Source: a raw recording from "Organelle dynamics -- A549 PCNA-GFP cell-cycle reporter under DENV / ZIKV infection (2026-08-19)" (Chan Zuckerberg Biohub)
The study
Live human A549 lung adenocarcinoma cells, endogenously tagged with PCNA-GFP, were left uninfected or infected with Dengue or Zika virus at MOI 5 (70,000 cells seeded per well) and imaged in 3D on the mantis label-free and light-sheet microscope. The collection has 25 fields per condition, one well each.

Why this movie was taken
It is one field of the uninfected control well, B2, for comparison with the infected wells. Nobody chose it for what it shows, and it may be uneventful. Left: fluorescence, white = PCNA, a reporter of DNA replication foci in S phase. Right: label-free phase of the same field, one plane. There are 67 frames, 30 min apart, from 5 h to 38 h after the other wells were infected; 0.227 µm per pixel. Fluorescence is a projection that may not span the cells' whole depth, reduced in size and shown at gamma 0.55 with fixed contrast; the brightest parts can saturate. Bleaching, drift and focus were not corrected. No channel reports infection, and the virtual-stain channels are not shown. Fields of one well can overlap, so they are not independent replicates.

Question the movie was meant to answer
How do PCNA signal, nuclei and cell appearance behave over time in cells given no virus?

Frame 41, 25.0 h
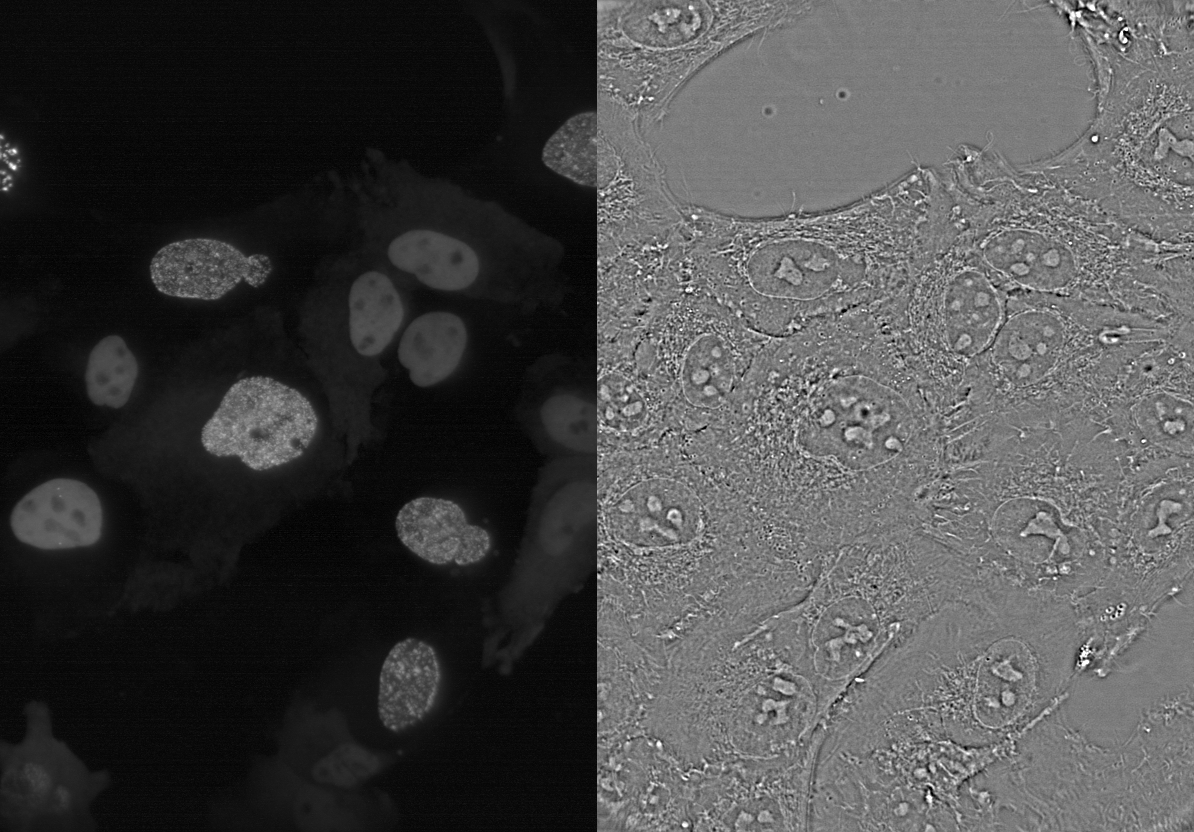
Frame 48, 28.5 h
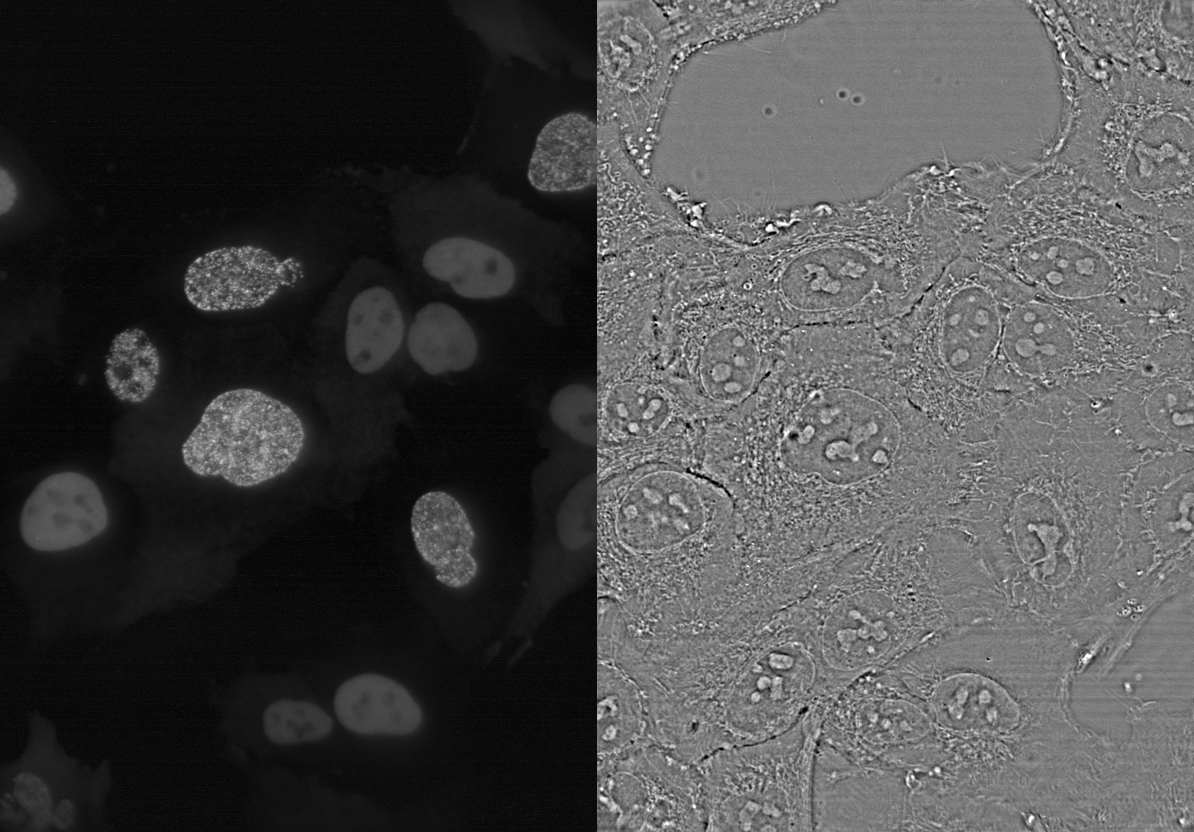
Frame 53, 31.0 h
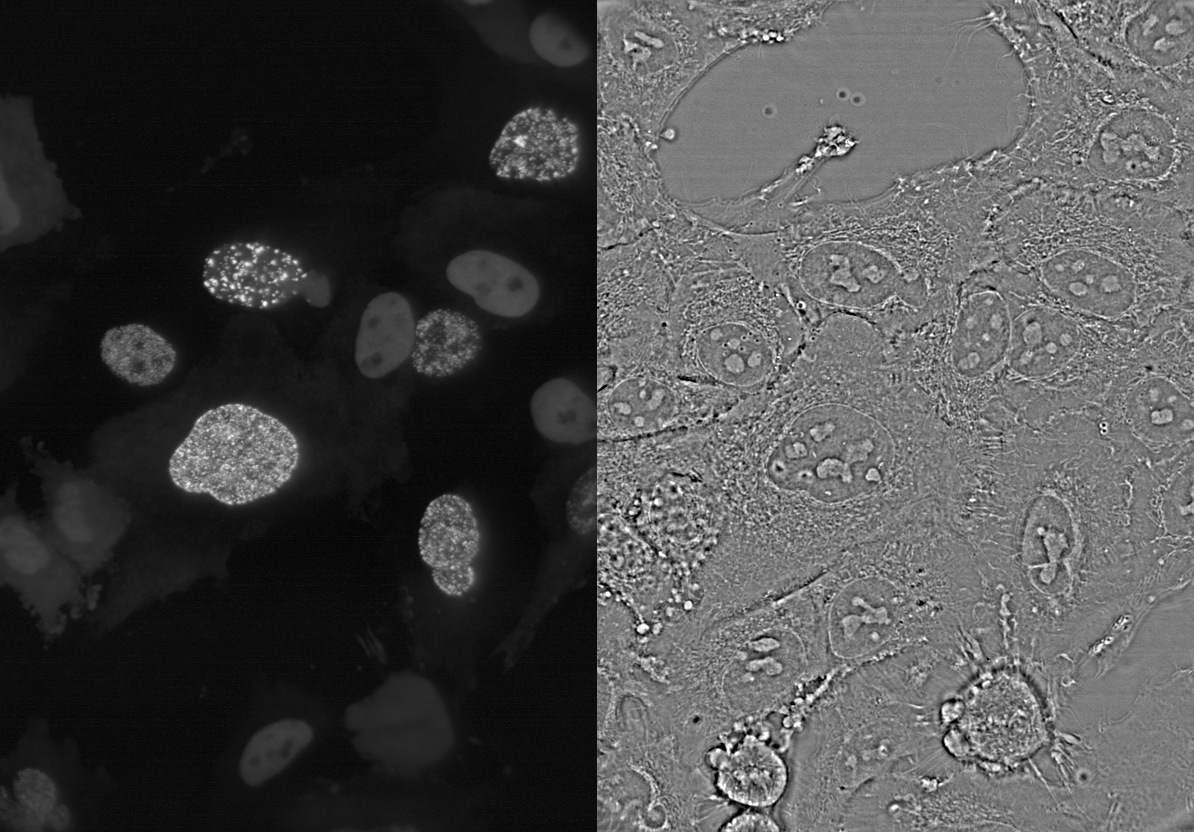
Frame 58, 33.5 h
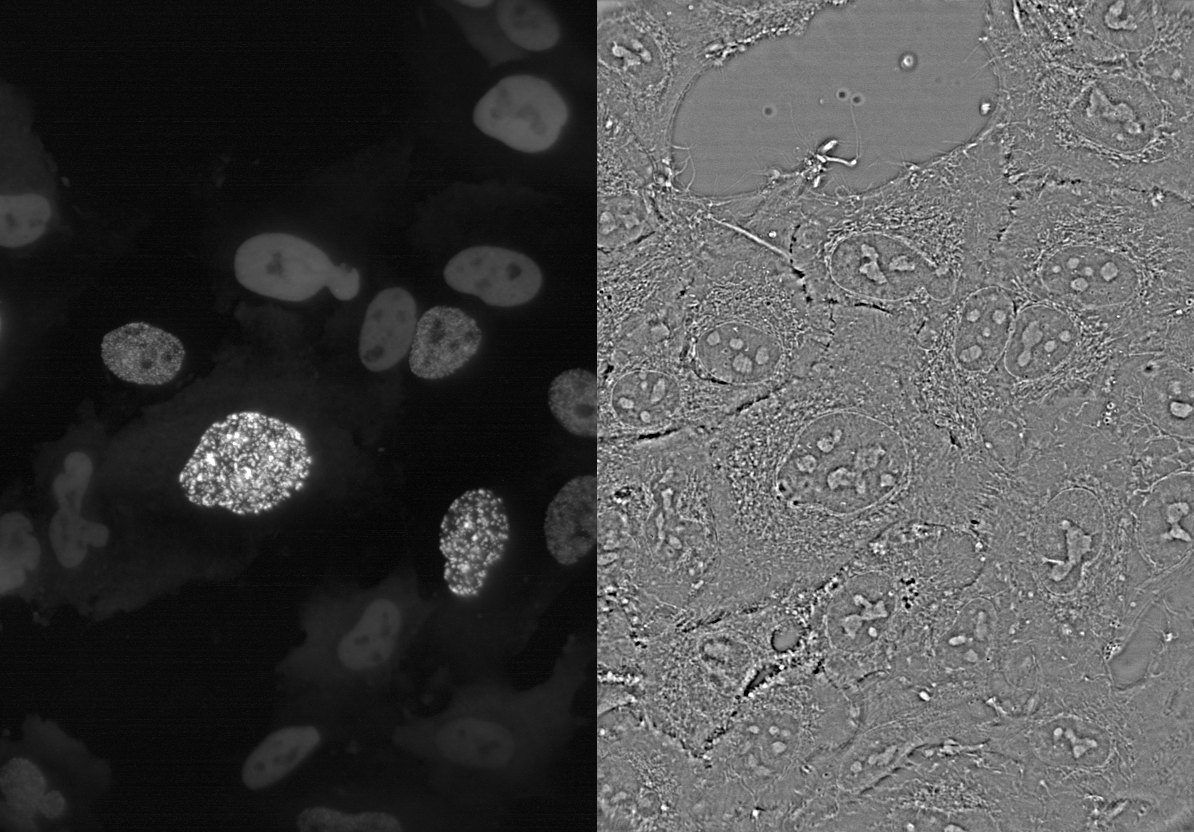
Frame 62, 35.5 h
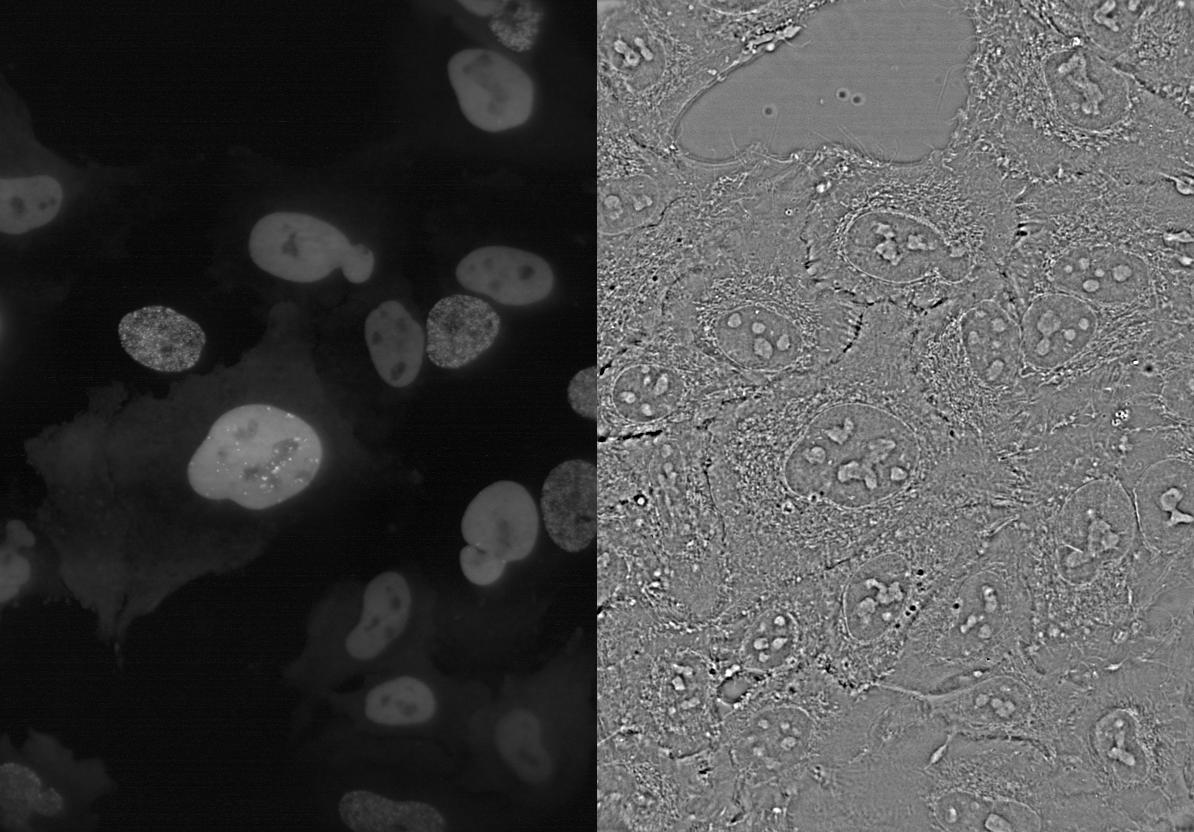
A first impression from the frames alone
A nuclear bud loses its replication foci before the main nucleus does, then refills with soluble PCNA. Seen: the bud carries foci from 16.0 h and a few dots at 30.0 h, but at 31.0 h it is a smooth, dim lobe while the main body is full of bright late-S foci. When those foci vanish by 31.5-32.0 h, the bud brightens to match the body. Known: in other cells, nuclear blebs are often enriched in open chromatin. Inference: the bud may hold mostly early and mid-replicating DNA, so it finishes first, and it shares a soluble PCNA pool with the body through an open neck. It would be a natural readout of which chromatin enters a bud.

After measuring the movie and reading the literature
Some nuclear buds lose replication foci early
In 2 of 4 budded nuclei followed in uninfected lung cancer cells, the bud lost nearly all its spots of DNA copying about 0.5 to 1.5 hours before the rest of the nucleus did, stayed smooth and dim, then brightened when copying ended; why is untested.

Said first: no test of cause could be run here. There is no DNA, lamin or EdU label, no stack and no photobleaching. What follows is a confirmed pattern in 2 of 4 buds from one uninfected well.

In the main movie a small bud fills with PCNA foci together with its nucleus from 16 h, and at 25-27 h has the body's focus density. It then falls to 12 foci at 29.0 h, 5 at 30.0 h, 3 at 30.5 h and about one at 31.0 h, while the body stays full of late-S foci until 31.5 h. The smooth lobe brightens gradually, then jumps as the body's foci go (19, 42, 64, 132). The first reader's description holds, with one correction: a dot stays in the bud after the body has nearly cleared, so the bud is nearly rather than fully emptied.

A bud in field 0036 repeats it with a clear 1.5 h lead. Two buds do not: one in the main movie and one in field 0078 keep late foci until their bodies finish, the latter slightly longer. They show that the count can find late foci in buds. They are also larger, so bud size or chance may matter.

The best reading is that these two buds hold little late-replicating chromatin by late S. The reader's version, that the DNA is early and mid-replicating and simply finishes, is somewhat favoured, since the field 0036 bud lost its foci at constant area. Thinning or withdrawal of chromatin remains open, since the main bud has a focus-free rim and its last foci sit near the neck; its measured area, however, rises and falls. A nucleolus-like body in the bud argues against an empty bag. A shared soluble PCNA pool is likely from the timing and from rough bud/body ratios of 0.78-1.19 afterwards, but during S the field 0036 lobe was only a third of the body's gaps, which blur or thickness might explain.

The projection could have contributed: it may miss foci outside the slab, and a thin bud shows fewer. The half-thickness correction leaves P 0.06 at 30.5 h and 0.003 at 31.0 h. Sharp edges and the second case make this unlikely, not excluded.

There is no source paper. The nearest opened paper, PMC13750403, reports low histone and near-normal soluble protein in blebs with variable chromatin. New here is only the live timing of foci in bud against body. Stacks with a DNA label, late EdU and H3K9me3 would decide.

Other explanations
(1) Projection: the archive's projection may not span the cell depth, so foci above or below the slab could be missed, and a thinner bud shows fewer foci; about 10-15%. Against: sharp lobe edge, sd/mean 0.06 at f53, the same kind of bud showed foci for about 15 h, second nucleus alike. Only stacks can exclude it. (2) Chance in a small bud: about 10%. The two early buds are the smaller ones (about 490 and 830 px; control discs 1009 px, and larger in 0078), which favours a size effect or chance over a bud-specific rule; at half thickness the f52 shortfall is P 0.06. Which chromosomes lie in a bud may decide the outcome, which merges with (a). (3) Rupture or a sealed micronucleus: under 5%; the lobe refills with the body. Cytoplasmic PCNA was not measured, and 30 min sampling would miss a rupture repaired in 10-15 min. (4) A general rule that buds lack late-replicating DNA: contradicted by 2 of 4 buds. (5) Bleaching, saturation, gamma: excluded as causes of the local difference.

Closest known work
Nearest, opened (passages only): PMC13750403. Same: blebs hold less histone than the body (H2B 0.58) but near-normal soluble NLS-GFP (0.91), with bleb-to-bleb variation in chromatin state. Differs: no replication or PCNA timing in the passages found. What is left as new: live bud-versus-body timing of replication foci within one nucleus, in 2 buds, with 2 that differ. Others opened in passages: PMC11883270, bleb DNA density about half, no replication foci found; PMC11883274, H3K9me3 domains can enter blebs, which fits the 2 control buds, fixed cells; PMC3206950, buds most frequent in S phase (early S highest) by BrdU in COLO 320DM, fixed; PMC13761373, blebs form mostly in G1 and persist to G2 or mitosis in MEFs, no replication. Not opened: PMC13060922 (preprint of PMC13750403). Helfand 2012, Lammerding 2006, Bercht Pfleghaar 2015: seen only as cited in PMC11883274. The search covers titles and abstracts of open papers, so older reports could be missed.

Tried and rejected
Automatic bud segmentation failed, because body halo merged with the dim lobe. A tracker followed the wrong nucleus. Comparing lobe with body gaps to prove one soluble pool during S: inconclusive in field_0036 (lobe about a third of the gaps), and invalid in main f53-54 because the body disc reached outside the nucleus. Swelling as the general cause: field_0036 bud area was flat while foci vanished. Focus counts in smooth buds at main f53-54 and field_0036 f35-38 are partly edge detections; I read these by eye. The field_0036 f28 ellipse was misplaced and ignored. Withdrawn from the first draft: 'foci disappear one by one in place' (not tracked), 'both buds grow' as steady growth, and 'one to several hours'. Searches for replication timing in blebs gave no direct match.

